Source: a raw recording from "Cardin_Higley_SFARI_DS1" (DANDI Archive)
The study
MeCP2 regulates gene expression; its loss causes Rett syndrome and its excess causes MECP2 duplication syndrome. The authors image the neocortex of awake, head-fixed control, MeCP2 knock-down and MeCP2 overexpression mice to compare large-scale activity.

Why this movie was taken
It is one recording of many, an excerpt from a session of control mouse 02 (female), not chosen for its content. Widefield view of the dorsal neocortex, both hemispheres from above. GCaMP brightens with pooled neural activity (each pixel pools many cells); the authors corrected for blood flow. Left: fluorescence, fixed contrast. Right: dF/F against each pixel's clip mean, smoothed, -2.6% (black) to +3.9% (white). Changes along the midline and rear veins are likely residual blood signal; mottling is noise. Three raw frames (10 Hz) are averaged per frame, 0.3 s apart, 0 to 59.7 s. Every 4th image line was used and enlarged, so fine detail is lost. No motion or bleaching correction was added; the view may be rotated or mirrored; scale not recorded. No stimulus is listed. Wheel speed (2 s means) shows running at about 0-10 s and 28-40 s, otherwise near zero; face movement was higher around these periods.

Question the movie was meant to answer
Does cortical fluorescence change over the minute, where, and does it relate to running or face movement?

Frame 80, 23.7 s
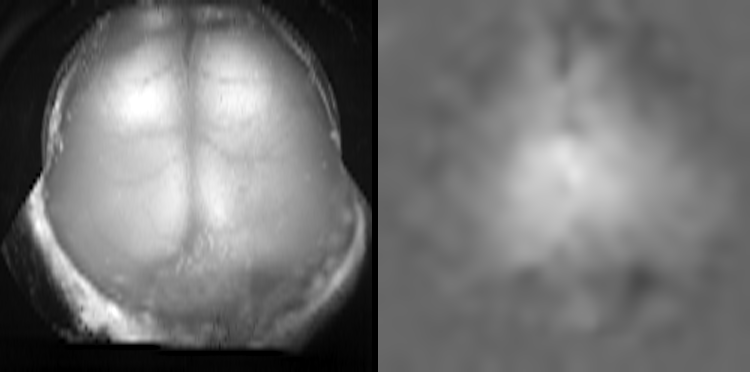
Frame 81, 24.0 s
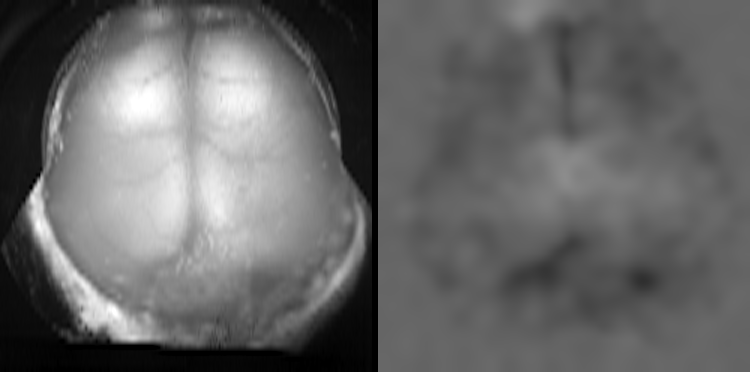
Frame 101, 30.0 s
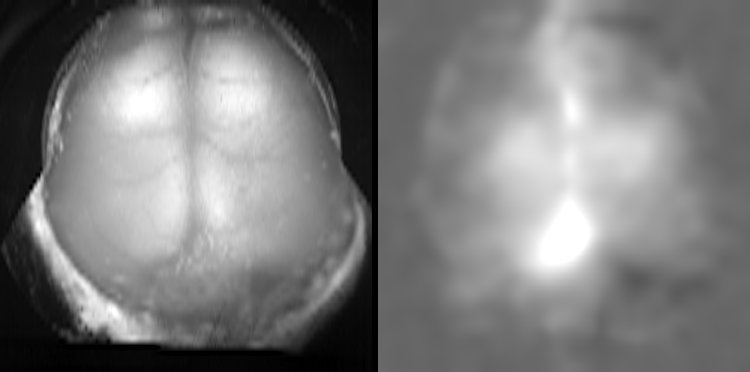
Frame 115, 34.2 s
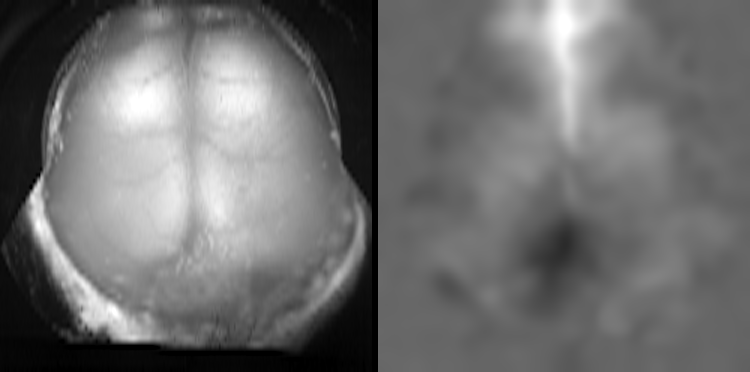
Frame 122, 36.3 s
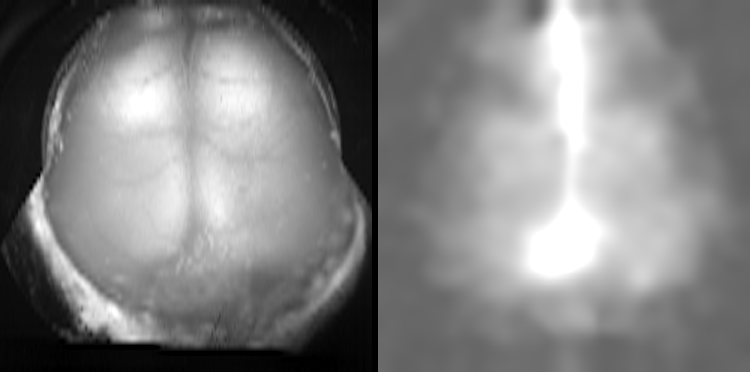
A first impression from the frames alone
Sub-second bilateral medial bursts at rest, resembling the first jump into running. Seen: with the wheel near zero, medial and parietal cortex jumps by about 1.5-2.5% within one 0.3 s frame at 23.7, 50.7 and 59.4 s. It loses most of the rise in 0.3-0.6 s. The jump at 29.4 s that opens the second run has much the same pattern. At 23.7 s the peak sits on the middle stretch of the midline, between the anterior sinus and the rear veins, where the vein-like signal is usually weakest, and the anterior sinus stays dark. This argues against a purely venous origin. Inference: one shared volley, perhaps with a brief arousal or body tensing, may either fade or lead into locomotion. Against a single event type: the 23.7 s burst is a smooth dome centred farther forward, whereas the 50.7 s burst lies farther back and is split by a dark sinus. The rear veins also jump each time, and a midline-centred dome could come from movement in depth.

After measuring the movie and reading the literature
Brief flashes of midline cortex at rest
While a mouse stood still, the middle of its cortex brightened on both sides three times for about half a second, in much the pattern that opened its next run; small unrecorded twitches are the likeliest cause, but brain movement or blood in the veins has not been ruled out.

Tests that could not be run come first. There is no reference wavelength, no face or body trace finer than 2 s, and only one run onset from rest in this clip. The cause of the bursts, and whether they predict running, is therefore untested.

What is seen: with the wheel still, medial and parietal cortex of both hemispheres brightened suddenly in 3 of 3 named moments, 23.7, 50.7 and 59.4 s. The rises are 3.0, 2.9 and 2.3% in one 0.3 s frame and largely gone in 0.3-0.6 s. They stand 5-9 robust SD above background; no other still moment in the clip does. All come from one movie of one mouse. In 0 of 5 other movies did the same cut find one; two hold weaker candidates.

The bursts are one type. Their maps correlate at 0.90-0.93, also without vein pixels. The 'dark sinus' is the resting state, clipped at 50.7 and 59.4 s; in all three events the sinus rises. The first reader's argument against veins fails, since the rear vein patch rises more than cortex in two of three. Against a purely venous account, the sinus rises half as much as cortex in bursts but 1.75 times as much in sustained running.

The likeness to the run's first frame is r=0.85-0.95, above all 88 other rest rises (maximum 0.64). It is not very specific: a plain central dome fits at 0.87-0.91, removing it leaves 0.48-0.84, jumps within running reach 0.83, and the same mouse's other run onset matches only 0.36-0.79.

Data handling: averaging three frames blunts and widens events, line skipping and 5-pixel smoothing help make the dome smooth, and the fixed contrast clipped the sinus. None creates a step at three isolated times. Movement in the image plane, flashes and repeated frames were checked and not found. Axial movement, or an error passed through the authors' blood correction, could have produced or enlarged them.

Likely cause, inferred: small twitches. Face movement in all three burst bins exceeds its neighbours (p=0.005, post hoc), and the pooled test in five other movies gives p=0.019, with only one significant alone. Burst size does not follow absolute face level. Resting mice twitch often and briefly, with whole-body movement (PMC13326863, the nearest paper), and brief whisking can engage retrosplenial neurons.

The two bursts that can be followed did not lead into running within 5 s. The record reports none of this and no source paper was found. What is left as new is small: a shared map between bulk-cortex rest bursts and one run onset.

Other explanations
1. Mechanical/venous: body tensing briefly empties midline and rear veins or moves the brain in depth (about 0.27, raised because of the dome fit). FOR: rear vein patch rises more than cortex in 2 of 3 events; a centred Gaussian dome fits at 0.87-0.91, as axial movement might give, although scattered deep fluorescence can also spread 3-4 mm; locomotion causes an early haemoglobin fall in sinus-draining veins (PMC11931294). AGAINST: anterior sinus/cortex is about 0.5 in 3 of 3 events but 1.75 in the run plateau, so not a short copy of the venous run signal; maps agree equally well without vein pixels; no in-plane shift, scaling or edge change.

2. Internally generated volley without movement, or aborted run start (about 0.15). FOR: onset match above all 88 other rest frames. AGAINST: 2 of 2 followable bursts were not followed by running within 5 s; local face rise; onset match to 808 only 0.36-0.79.

3. GCaMP epileptiform events (about 0.04): >10% dF/F, 0.1-0.5 Hz in PMC5604087; here about 3% and 3 events, non-periodic.

4. Light flash, splice or display artefact (about 0.03): dark corner and bone steady, no duplicates, rise lasts 2-3 frames.

5. Noise (<0.01): checks.

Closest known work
Nearest: PMC13326863 (opened): brief whisking without locomotion, a few hundred ms, with whole-body twitches and pupil dilation; auditory cortex neurons respond. Same: sub-second rest events with tiny movement. Differs: two-photon, auditory cortex, no dorsal map.
PMC11136495 (opened): two-photon pan-cortical; 'twitch', 'whisk', 'walk' motifs align with different neuron groups, whisk-without-walk with retrosplenial, secondary visual and barrel. Differs: one preliminary session, no bilateral widefield burst compared with run onset.
PMC10238096 (opened): twitches <0.5 s at rest; cholinergic/noradrenergic axons across dorsal cortex. Differs: neuromodulatory axons.
PMC10120783 (opened): widefield GCaMP6f, widespread rise at spontaneous locomotion start; no isolated rest bursts in the passages read.
PMC11931294 (opened): early haemoglobin fall in draining veins at locomotion onset; venous rival.
PMC5604087 (opened): epileptiform events in GCaMP6 lines; larger.
PMC7647397 (opened): deep fluorescence can spread 3-4 mm.
PMC10570354 (opened): nothing on this in passages read.
Left as new: only that bulk-cortex rest bursts shared a map with one run-onset frame, in 3 events of 1 mouse.

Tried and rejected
Frontal precursor: anterior-lateral patches sit only at the 74th-94th percentile of rest frames before the bursts. Fast-decay argument against GCaMP: first-drop time constants 0.36, 1.28, 0.26 s, but the indicator variant is not recorded and 0.3 s frames are too coarse. Midline peak as evidence against veins: withdrawn, rear veins rise as much or more. Strong claim of a specific run-onset map: weakened by the dome fit, in-run jumps and the 808 onset. Burst size against absolute face level: no relation. In-plane motion and zoom: none. Rest bursts above 5 SD elsewhere: none.

